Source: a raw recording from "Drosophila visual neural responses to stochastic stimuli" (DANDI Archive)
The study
The authors alter ion channel expression in single cell types of the fly motion-detection circuit and ask how the timing of excitatory and inhibitory inputs sets the speed tuning of the direction-selective T4 and T5 cells. Mi1 is an excitatory medulla input to T4 (light edges).

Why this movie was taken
It is one of many recordings of visual responses in control and manipulated neurons; nobody chose it for what it shows. A living female Drosophila expresses the bacterial sodium channel NaChBac in Mi1; Mi1 axons in the optic lobe carry GCaMP6f (brighter when calcium rises). Two-photon imaging, 930 nm excitation, one fluorescence panel. The session used visual stimuli, but what was shown during this clip and when is not stored. The clip is raw frames 363-1142 of 11577, four averaged per frame: 195 frames, about 0.31 s apart, 0 to 59.69 s from clip start (using the stated 13 Hz; the series header says 3 Hz, taken to be an error). Averaging hides faster changes. Frames appear already motion-corrected, so jumps or black margins may be artefacts; three raw frames were moved back. Horizontal stripes or uniform flicker are probably stray stimulus light. Fixed contrast, 1 px smoothing; bleaching uncorrected; scale unknown; orientation may be rotated or mirrored.

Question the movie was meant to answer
How does calcium in Mi1 axons expressing NaChBac behave over time during a visual stimulus session, and where in the field does it change, if at all?

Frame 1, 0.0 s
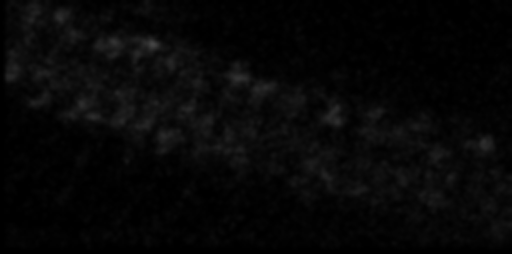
Mi1 neurons repeat once per column across the fly's medulla, so their axon terminals, side by side, form a map of visual space. From other work, photoreceptors drive L1, whose glutamate inhibits Mi1. A brightening quiets L1 and releases Mi1, which depolarizes, opens calcium channels in its terminals and releases acetylcholine onto T4 dendrites. T4 compares this input with differently timed ones to detect moving light edges. Mi1 normally signals mostly with graded voltage. NaChBac adds a voltage-gated sodium current that inactivates slowly, so a small depolarization could grow into a large, prolonged one. The recording can test whether calcium in these axons then follows the stimulus, outlasts it or rises spontaneously, and whether columns act singly or together.

At the start the terminals are mostly quiet: GCaMP6f is dim throughout the oblique band of neuropil, probably the proximal medulla layer where Mi1 meets T4. Scattered small patches, many along the band's two margins, are modestly brighter than their neighbours. They may be terminal swellings with more indicator or more membrane in the focal plane, or columns with slightly higher calcium. One frame cannot separate these, so NaChBac has not visibly locked the whole population into a high-calcium state.

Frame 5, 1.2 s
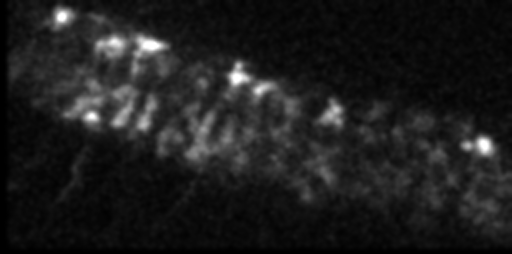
The Mi1 terminals fire a large calcium transient that spreads across the column map within a second. Columns in the half of the band nearest the field edge brighten together by 0.3 s, most of the rest by 0.6 s, and a swelling near the opposite end only by 0.9 s; one short stretch in the later half lags its neighbours. By then the field-edge half is already fading, and at 1.2 s it is dimmer still. The background outside the tissue also steps up by 0.3 s and stays evenly bright, probably stray stimulus light. That favours a sudden brightening over much of the eye, releasing many columns from L1 inhibition almost at once, over a slow moving edge. The staggered timing argues against a focus shift.

Calcium also rises in thin processes joining one margin of the band, probably axon shafts, so that margin should face the distal medulla and depolarization reaches beyond the terminals. NaChBac may amplify this. Many diffuse terminals recover within about a second, so it is not holding them in a long plateau. Several swellings along the opposite margin stay bright. Many were the brighter patches at rest, favouring more indicator or membrane there, although slower calcium clearance could contribute.

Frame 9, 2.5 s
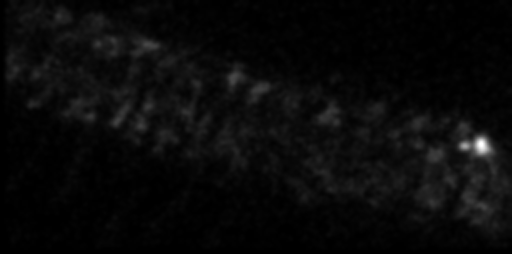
Mi1 terminals now clear their calcium across most of the map, but the columns at the field edge, among the first to fire, rise a second time. At the opposite end, which fired last, terminals and margin swellings dim steadily from 1.2 s and are close to their resting level by 2.5 s; the thin processes outside the band fade too. At the field edge, terminals fall until about 1.5 s, brighten modestly again to about 2.2 s, then decline. The even background glow, probably stray stimulus light, lasts until about 2.2 s, so continued visual drive could be reviving these columns. Returning L1 inhibition, potassium currents or NaChBac inactivation could repolarize the axons and close calcium channels; the movie cannot separate these.

The margin swellings called bright at 1.2 s were mostly just slower to recover: they drop to slightly above their neighbours, as at the start, consistent with more indicator or membrane there. One swelling at the field edge and its small neighbour are the exception, still bright about two seconds after they first fired. Their neighbours' second rise suggests renewed calcium entry there; prolonged NaChBac-driven depolarization or slow calcium clearance could add to it.

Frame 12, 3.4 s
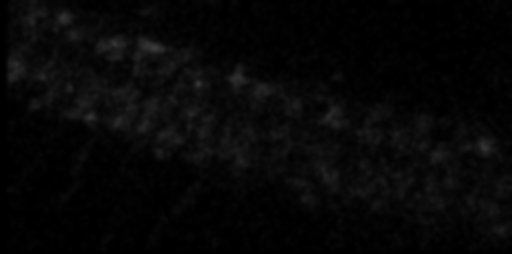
The last active Mi1 terminals shut down, returning the column map to rest. The late-recovering swelling at the field edge, still bright at 2.5 s, loses more than half its signal by 2.8 s, then fades more gradually to slightly above its surroundings at 3.4 s. Its small neighbour falls with it, as expected if both belong to one axon, though the movie cannot prove that. Nearby terminals across the band also dim, mostly by 2.8 s. Swellings elsewhere barely change, so a focus shift is unlikely.

This rapid fall weakens slow calcium clearance as the reason the swelling outlasted the others. More likely, calcium kept entering until the drive stopped: the even background glow, probably stray stimulus light, had ended just before 2.5 s, and returning L1 inhibition would repolarize the membrane. Prolonged NaChBac depolarization could still have helped hold it. Signal saturation could also have masked an earlier decline. Either way, NaChBac leaves these axons able to reset within a few seconds, and no second wave has begun.

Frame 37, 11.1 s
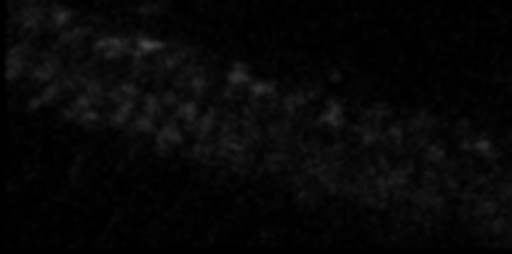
Mi1 terminals stay at rest for the next 7.7 s, with no second calcium wave visible. GCaMP6f remains dim across the column map, and the same margin swellings stay slightly brighter than their neighbours, including the one that recovered late. This persistence supports more indicator or membrane there rather than leftover calcium. Terminal clumps at the end that fired last look a little more distinct at 11.1 s, but the difference is within the flicker of the preceding frames, so it is not evidence of a new response.

The quiet suggests that the resting membrane sits below the range where NaChBac would regenerate depolarization, probably helped by potassium leak and L1 inhibition. In other neurons NaChBac commonly produces plateau-like depolarizations longer than 100 ms, yet in fly Kenyon cells it lowers excitability (PMC12487611), so its effect here cannot be assumed. It drives no sustained rhythm of large waves over this interval. With the background light also low, that makes a visual trigger for the first wave more plausible, though infrequent spontaneous waves remain possible. Small or brief single-column events could also escape detection.

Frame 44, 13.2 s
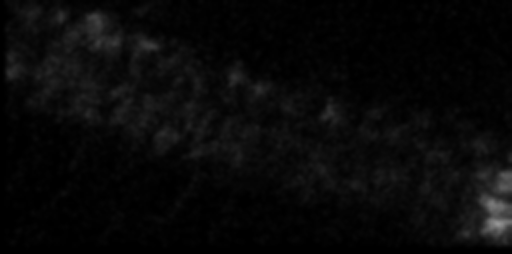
Mi1 terminals end their rest with two localized calcium rises at opposite ends of the column map, while the columns between stay quiet. A small patch along one margin, next to the brighter resting swellings, rises slightly at 12.6 s, peaks at 12.9 s and is already fading at 13.2 s. At the other end, terminals near the margin where the axon shafts enter are barely above rest at 12.9 s, then brighten abruptly into several clumps at 13.2 s, where the field edge cuts them off.

This shows that small groups of axons can be active without recruiting the whole map. The stronger rise fits L1 inhibition lifting locally, perhaps as a bright edge reaches those columns, with NaChBac steepening the depolarization; spontaneous firing is also possible. The earlier patch need not share that cause. Tissue movement might contribute to it, but the mostly stable swellings between make a focus shift a poor explanation for the large rise. Whether it will spread is not yet visible.

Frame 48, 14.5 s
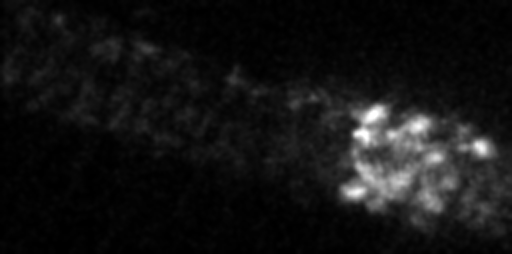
The calcium rise at the field edge becomes a second wave, entering the column map one group of Mi1 terminals at a time. By 13.5 s a margin swelling and its small neighbour are intensely bright. The next arbor, a swelling with two branches reaching across the band, is filling then and bright by 13.8 s as a unit, probably a single Mi1 axon. Further columns follow at 14.2 s, and by 14.5 s faint terminals brighten just ahead while the rest of the map stays dark. The front moves at a roughly steady pace, about a third of the imaged band per second. Behind it, terminals at the edge fade and the first swelling dims sharply between 14.2 and 14.5 s, so activity is a moving zone.

This wave is slower than the first, which lit this whole end within 0.3 s, and here neighbouring columns are clearly recruited in turn. A bright edge moving across that part of the eye would explain this; spontaneous spread through lateral coupling is possible. NaChBac may strengthen each response, yet it neither recruits all columns at once nor prevents recovery.

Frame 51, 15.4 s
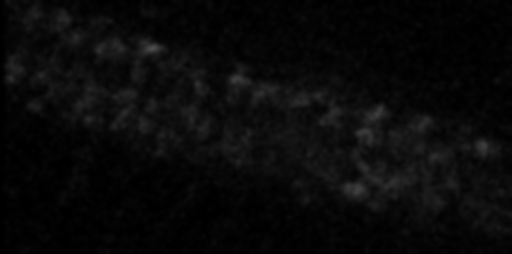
The second wave weakens partway across the column map, and its Mi1 terminals shut down in the order they fired. At 14.8 s one more group ahead of the strongly active block brightens modestly, a margin patch with faint terminals across the band, keeping the pace of the front. The field-edge columns have been dimming since about 14.2 s, whereas those at the block's inner limit only start to fall at 14.8 s. All keep fading at 15.1 s and are near rest by 15.4 s, while the far columns never clearly join.

Each strongly active column stays above half its peak for about 0.9 s, whenever it fired, and endings are spread over about 0.8 s. That fits a bright edge giving each column a brief response in turn, or a similar intrinsic recovery in each axon, including NaChBac inactivation. Response size drops sharply at the inner limit, yet timing stays on course, so weaker visual drive or local inhibition there is more likely than a spreading wave that simply ran out. The rapid reset again shows no lasting NaChBac plateau.

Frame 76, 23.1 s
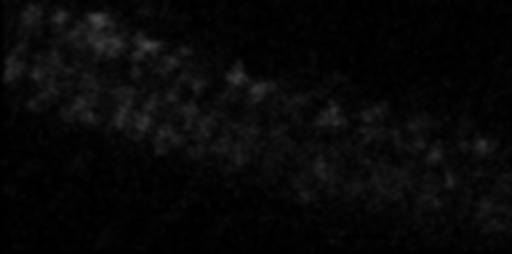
Most Mi1 terminals return to rest and stay there, while one small group at the end of the map opposite the second wave becomes active locally. The faint calcium left by that wave, including a patch at the margin where axon shafts enter, has cleared by 16.6 s, and no third wave is visible through 23.1 s. A margin patch beside the resting swellings, probably the one that flickered at 12.9 s, is dim at 17.8 s, brightens abruptly to a first peak at 18.5 s and falls back partway by 19.7 s. It then climbs again, is strongest around 20.6-21.8 s and is weaker at 23.1 s.

The fast first rise resembles the brief event at 12.9 s, so one or a few axons probably fire and then remain weakly depolarized. NaChBac could help sustain this; weak local visual drive or repeated small events could look the same. Its neighbours along the margin change little, which argues against a broad focus shift, but slight tissue drift could bring one swelling into the plane. If the rise is real calcium, activity in one place does not necessarily spread to neighbouring columns.

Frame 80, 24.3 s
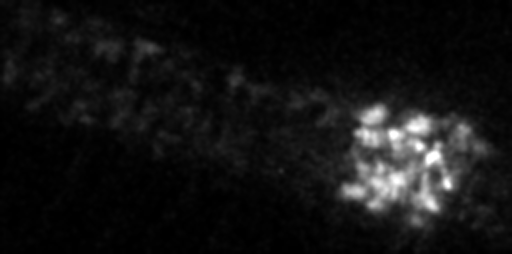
Mi1 terminals fire a third wave, this time starting partway along the column map and moving toward the end where the second wave entered. A margin patch rises faintly at 23.7 s. By 24.0 s terminals spanning the depth of the band just beyond it are bright, with fainter ones ahead, and by 24.3 s a compact group of columns is strongly active. The weak starting patch is already fading, and the rest of the map stays quiet. A motion-correction margin partly hides the far end at 23.7 s, so the earliest timing there is uncertain.

The group includes a two-branched arbor resembling the one that filled in the second wave, suggesting the same axon can be driven from either direction. A bright edge releasing L1 inhibition over part of the eye fits; spontaneous local spread remains possible. NaChBac may steepen the responses, but evidently does not force distant columns to fire. The slow rise at the opposite end has subsided without spreading there.

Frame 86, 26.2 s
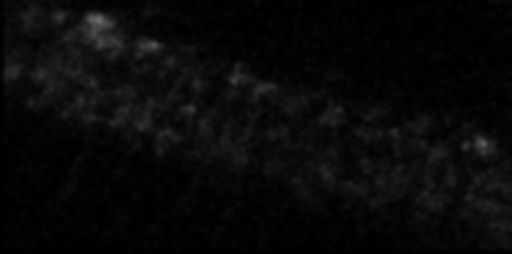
The third wave runs on to the field edge, and its Mi1 terminals then shut down in roughly the order they fired. By 24.6 s the edge columns have filled, including the margin swelling and small neighbour seen in both earlier waves, while the terminals that fired first are dimming. Those are faint by 24.9 s, the two-branched arbor follows, and the edge terminals fade last. The staggered ending matches the second wave's with the direction reversed, and fits a bright feature passing each column in turn, or a similar intrinsic recovery in each axon.

The margin swelling stays intense through 25.2 s, drops by 25.5 s and is dim, though still above rest, at 26.2 s. It spends about 1.2 s above half its peak, against about 2.3 s in the first wave, so NaChBac is not imposing a fixed-length plateau; input probably shapes the duration.

At the opposite end, probably the same margin patch that rose before brightens again from about 24.9 s, still without recruiting neighbouring columns. Weak local depolarization or slight drift could cause this.

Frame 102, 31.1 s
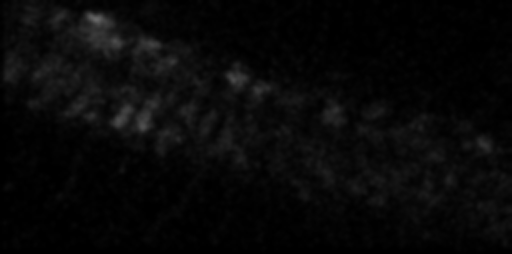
Most Mi1 terminals rest after the third wave, while two neighbouring clumps at the margin where axon shafts enter, at the end of the band that fired later in wave one, slowly gain calcium signal. They are barely distinct at 27.1-27.7 s, clearer by 28.6 s and strongest at 30.2-31.1 s. The rise takes about three seconds, whereas the waves filled a column within a fraction of a second, and it stays far weaker. Weak, sustained depolarization of one or two axons, held up by a small NaChBac current or by reduced L1 inhibition, could let calcium trickle in without a full response. The patch on the opposite margin stays bright meanwhile.

Slight focal drift is an alternative: a thin process running from the margin toward these clumps comes and goes between frames, and a few swellings elsewhere along the margin also look slightly brighter. Nothing spreads to neighbouring columns. The swelling at the far edge finishes recovering by about 27.1 s, so the third wave leaves no NaChBac plateau there.

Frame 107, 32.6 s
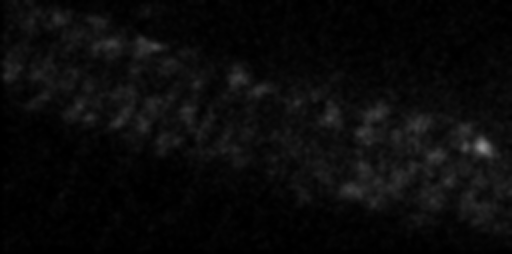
Mi1 terminals fire a fourth wave that nearly repeats the second, only faster. By 31.4 s the columns nearest the field edge are active across the band, with the late-recovering margin swelling brightest. By 31.7 s the block is intensely active up to a sharp inner boundary, crossed in about 0.3 s rather than 1 s. At 32.0 s one more margin patch just beyond it brightens weakly, with faint terminals across the band, while the whole block is already dimming. All fade nearly together and are near rest by 32.6 s, except for the margin swelling, a little above its surroundings.

The second wave weakened, and the third began, near what looks like the same boundary. Columns beyond it fired in wave one, so they are not incapable of responding. The edge of a shared visual input, such as a bounded stimulus, is therefore more likely than random failure of spreading activity. Unlike the ordered endings of waves two and three, the decline is nearly simultaneous, as expected if returning L1 inhibition reaches the block at once or if similar recoveries follow nearly joint onsets.

The two slowly risen clumps and the opposite margin patch fade, consistent with weak depolarization ending or with drift.

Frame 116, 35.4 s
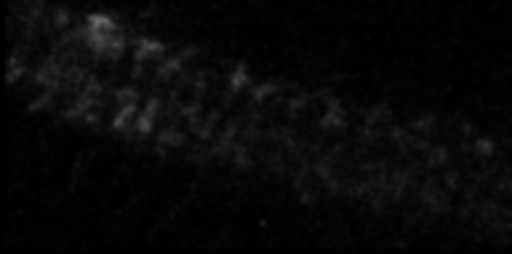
The Mi1 terminals of the fourth wave finish resetting, and weak activity then builds at the opposite end of the column map. By 33.2 s the margin swelling near the field edge has lost most of its remaining signal, and it stays slightly above its dim surroundings. Again NaChBac leaves no plateau.

From about 33.8 s, the two clumps at the shaft-side margin that rose slowly before wave four become more distinct. The flickering patch on the other margin follows at 34.5 s, and both are clearest at 35.4 s. The same sites rising again, gradually, suggests a few axons sitting closer to threshold, perhaps through stronger NaChBac expression or weaker L1 inhibition.

The edge end does not brighten with them, which argues against a uniform signal change. However, faint thin processes outside the band also come into view, so a slight tilt or drift of the tissue could mimic a calcium rise. No spread is visible yet.

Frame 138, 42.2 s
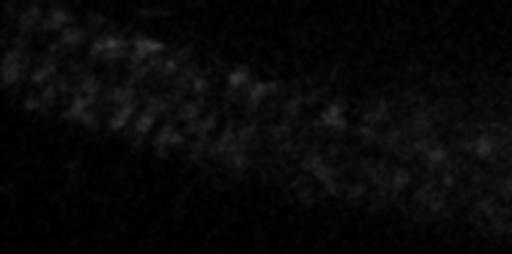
A few Mi1 terminals hold a weak calcium rise for several seconds, then let it go without starting a fifth wave. The two clumps at the shaft-side margin keep gaining signal to about 37.5-38.8 s, when they resolve into two parallel stripes reaching into the band with a dark gap between them, as expected of arbors in neighbouring columns. They are dimmer by 40.0 s and near rest at 42.2 s. The patch on the other margin fluctuates, is bright again at 38.8 s and has mostly faded by 42.2 s, while the field-edge end stays quiet until a faint rise at the very end.

NaChBac inactivates slowly, but the plateaus it produces in other neurons are typically described in hundreds of milliseconds rather than seconds (PMC12487611), so a single lingering opening fits this poorly. Weak sustained input, or a small NaChBac current persisting near threshold, is likelier. Both sites fade as a faint background glow, possibly stray stimulus light, builds from about 39 to 42 s, which favours a shared visual influence; tissue drift remains possible because the margin patch also changes shape.

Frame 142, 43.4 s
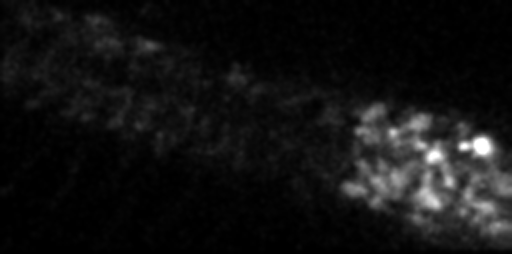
Mi1 terminals at the field-edge end fire a fifth wave, this time almost as one block. At 42.5 s they brighten faintly together, most strongly around the late-recovering margin swelling, with a slight rise reaching the middle columns. By 42.8 s the block is intensely active up to the familiar inner boundary; its columns reach half their peak within about 0.1 s of one another. It stays high at 43.1 s, with the two-branched arbor sharply resolved, then dims throughout by 43.4 s, while the margin swelling remains near saturation.

Such a joint onset fits L1 inhibition lifting over a bounded region, perhaps as a broad bright stimulus appears or a fast edge crosses it. Synchronized spontaneous firing is less likely but possible. NaChBac's threshold could sharpen the boundary by amplifying only strongly driven axons.

The margin patch just beyond it peaks weakly at 42.8 s and fades by 43.1 s, before the block declines. A shutdown shared by all columns therefore cannot account for its brief response; weaker drive or surround inhibition might. The opposite end, where calcium rose slowly before, is not recruited.

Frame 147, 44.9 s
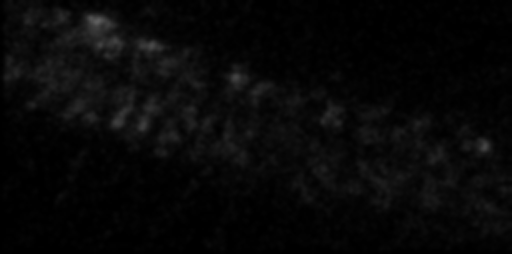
The Mi1 terminals of the fifth wave reset together, again leaving no NaChBac plateau. Across the block, the signal falls by roughly half by 43.7 s, is faint by 44.0 s and approaches rest by 44.3-44.6 s. This fall, alike in margin swellings and in branches across the band, suggests calcium entry has largely stopped throughout the block and that pumps, exchangers and GCaMP6f's own unbinding now set the pace. Returning L1 inhibition could close the channels in step, although similar intrinsic recovery after a joint onset would look the same.

The late-recovering swelling starts from saturation, then falls on a similar course to slightly above its neighbours. Its lag here may therefore reflect a higher peak rather than prolonged depolarization.

At the opposite end, the margin patch brightens fairly steadily from about 43.4 s, as the wave ends, while the paired shaft-side clumps gain only slightly. The clumps look sharp at 43.7 s, blurred at 44.0 s and distinct again by 44.6-44.9 s with little change in signal, so that flicker is probably movement or noise. The patch's steadier course is more like weak calcium entry, though drift is not excluded.

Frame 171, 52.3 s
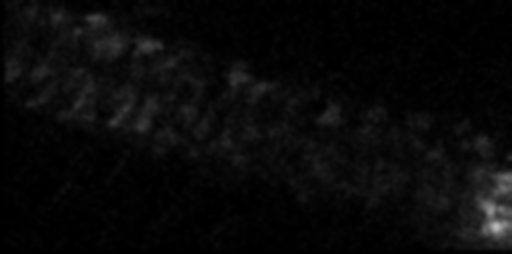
Mi1 terminals rest for about seven seconds, then a sixth wave enters from the field edge. Between 52.0 and 52.3 s, terminals near the margin where axon shafts enter go from near rest to bright clumps, much as the second wave began. The late-recovering swelling stays at its resting level; as arbors slant across the band here, the active terminals probably belong to columns just beyond it. A bright edge lifting L1 inhibition there first would fit, as would spontaneous onset. Onsets now fall roughly 8-13 s apart, which suits repeated stimulus trials but could also be a slow intrinsic rhythm.

Before this, the margin patch and paired shaft-side clumps at the opposite end brighten gradually, peak around 47.4-49.8 s and are roughly half-faded by 51.1 s, falling on toward rest by 52.3 s. Such a smooth, seconds-long course favours weak sustained depolarization, perhaps with NaChBac's help, though slow drift would look similar. They decline as a faint background glow, possibly stray stimulus light, rises near 50-51 s. Because these sites are falling before the wave starts at the far end, they probably do not trigger it.

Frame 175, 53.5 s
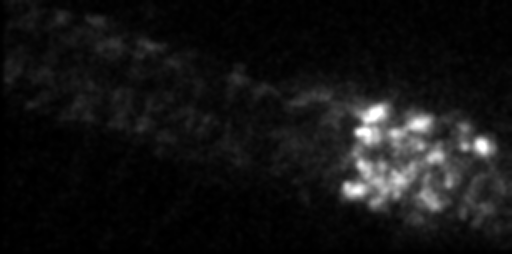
The sixth calcium wave sweeps inward from the field edge, recruiting Mi1 columns in turn. At 52.6 s the late-recovering swelling and its small neighbour are already intense while the two-branched arbor is only filling, so the swelling fired after the edge terminals, as expected if those belong to columns just beyond it. The arbor is bright at 52.9-53.2 s. The front keeps a roughly steady pace, about a third of the imaged band per second, and by 53.5 s the strongest terminals lie at the familiar inner boundary, while the edge terminals, arbor and swelling dim behind it.

This moving zone closely resembles the second wave in path and speed, and fits a bright edge lifting L1 inhibition column by column, although lateral spread is possible. Axons behind the front recover while those ahead still fire, so NaChBac does not hold them on. The strong margin patch at the front is the block's innermost group, which fired strongly in the earlier waves too. A faint streak beyond it lies at the group that responded only weakly before, probably an early response there; most of the map stays quiet.

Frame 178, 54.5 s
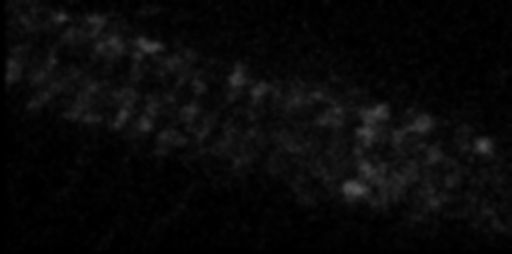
The sixth wave weakens past the boundary and ends: the Mi1 columns beyond it respond weakly while the strongly active block shuts down in the order it fired. By 53.8 s, the faint streak beyond the front becomes a clear margin patch with diffuse signal across the band, while calcium is already falling at the front, in the two-branched arbor and in the late-recovering swelling. The patch fades by 54.2 s, and by 54.5 s nearly everything is close to rest.

The patch is the same weak group beyond the boundary seen in waves two and four. Repeated weakening at one place favours a limit to the visual drive, such as a stimulus border where L1 inhibition lifts only partly, although local inhibition could also hold back a spontaneous wave. Field-edge columns fall first and boundary columns about 0.6-0.8 s later, each having stayed above half-peak for about 0.9 s. That nearly copies the second wave, as expected of a repeated stimulus passing each column in turn; similar intrinsic recovery in every axon, including NaChBac inactivation, would also preserve the order. NaChBac leaves no plateau.

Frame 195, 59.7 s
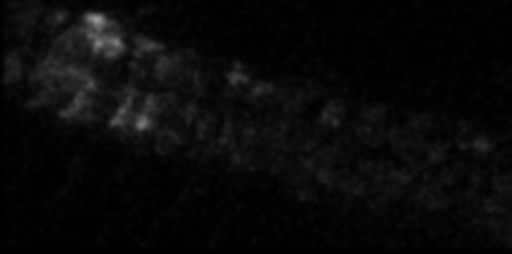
Mi1 terminals of the sixth wave finish resetting by 55.4 s, and the opposite end of the column map then gains calcium slowly, its strongest such rise among the frames seen. The margin patch there brightens by 56.3 s and is bright at 57.8 s. The paired shaft-side clumps follow, strongest around 58.8 s, when a third clump farther along and diffuse terminals between the margins are also raised. At 59.7 s this activity has levelled off, with the margin patch's outer part slightly dimmer.

Several columns now rise together, more than the one or two axons that stood out earlier. Similar rises followed waves two to five, suggesting a steady background drive, or release from lateral inhibition, between stimuli. NaChBac might help sustain weak depolarization, but no column here fires abruptly. Stable swellings in the middle argue against a broad focus shift, though local tilt remains possible. The field-edge columns stay quiet, and no seventh wave appears before the clip ends.

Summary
Mi1 terminals tile the medulla as a map of visual space. In other work, brightening quiets L1, releasing Mi1 from inhibition; Mi1 depolarizes, calcium enters its terminals and acetylcholine reaches T4. NaChBac is expected to amplify and prolong that depolarization, although in Kenyon cells it lowers excitability (PMC12487611).

Here the terminals mostly rested, interrupted by six calcium waves. The first (0.3-3.4 s) began in the half nearest the field edge, reached the opposite end within a second, and revived at the field edge before ending there. It coincided with a two-second step of even background glow, probably stray stimulus light. The other five stayed mainly within a block at the field edge. Waves two (13.2-15.4 s) and six (about 52-55 s) moved inward; wave three (23.7-26.2 s) ran outward; all three ended in firing order. Wave four (31.4-32.6 s) filled the block quickly and wave five (42.5-44.6 s) almost at once, with nearly joint endings. Between waves, a few columns at the opposite end brightened slowly, most at 56-59.7 s. Visual drive explains the waves best, but the movie cannot confirm it.

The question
Partly answered. Calcium in NaChBac-expressing Mi1 axons rises in brief, strong waves separated by long rest, with onsets about 8-13 s apart. The first spans the map (0.3-1.2 s); later ones occupy mainly the field-edge block, as at 13.2 and 43.4 s, while most other columns stay near rest. In the later waves each block column stays above half-peak for about 0.8-1 s, and recovery is visible at 3.4, 15.4, 26.2, 32.6 and 44.6 s, so no lasting plateau appears. Weaker, slower changes affect the opposite end (18.5, 20.6, 37.5-38.8, 59.7 s). A control fly without NaChBac, under an unknown stimulus, shows column transients of roughly similar length (mostly 0.7-1.5 s). The first wave is very probably visual, since a fly with slowpoke overexpression has the same glow step at the same raw frames. Without stored stimulus times the later waves cannot be assigned securely, and without matched stimuli the effect of NaChBac cannot be isolated.

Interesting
1. Waves two, four, five and six drop sharply in strength at one inner boundary, with weak responses just beyond, and wave three starts near it. Those farther columns fired in wave one. The boundary could mark a stimulus border or local inhibition. Repetition: confident; cause: uncertain. Test: map receptive fields and shift the stimulus.

2. Wave direction reverses, waves two and six are near copies, and each column's response lasts about as long whichever way the wave runs. Timing may therefore follow a moving shared input that gives each column one brief response; NaChBac could still shape that duration. Moderately sure, since averaging and GCaMP6f blur timing. Test: voltage imaging with edges of known direction and speed, against controls without NaChBac, plus darkness to reveal spontaneous waves.

3. The opposite end brightens slowly after waves two to five, and most after six, and tends to fade as the background glow rises. This could be weak depolarization near threshold, or release from lateral inhibition in the dark. Moderate confidence: neighbouring swellings stay fairly steady and the changes do not track the size of image shifts, but tilt could still mimic them. Test: volumetric imaging with a calcium-insensitive red marker, then silence L1 or lateral inhibitory neurons.

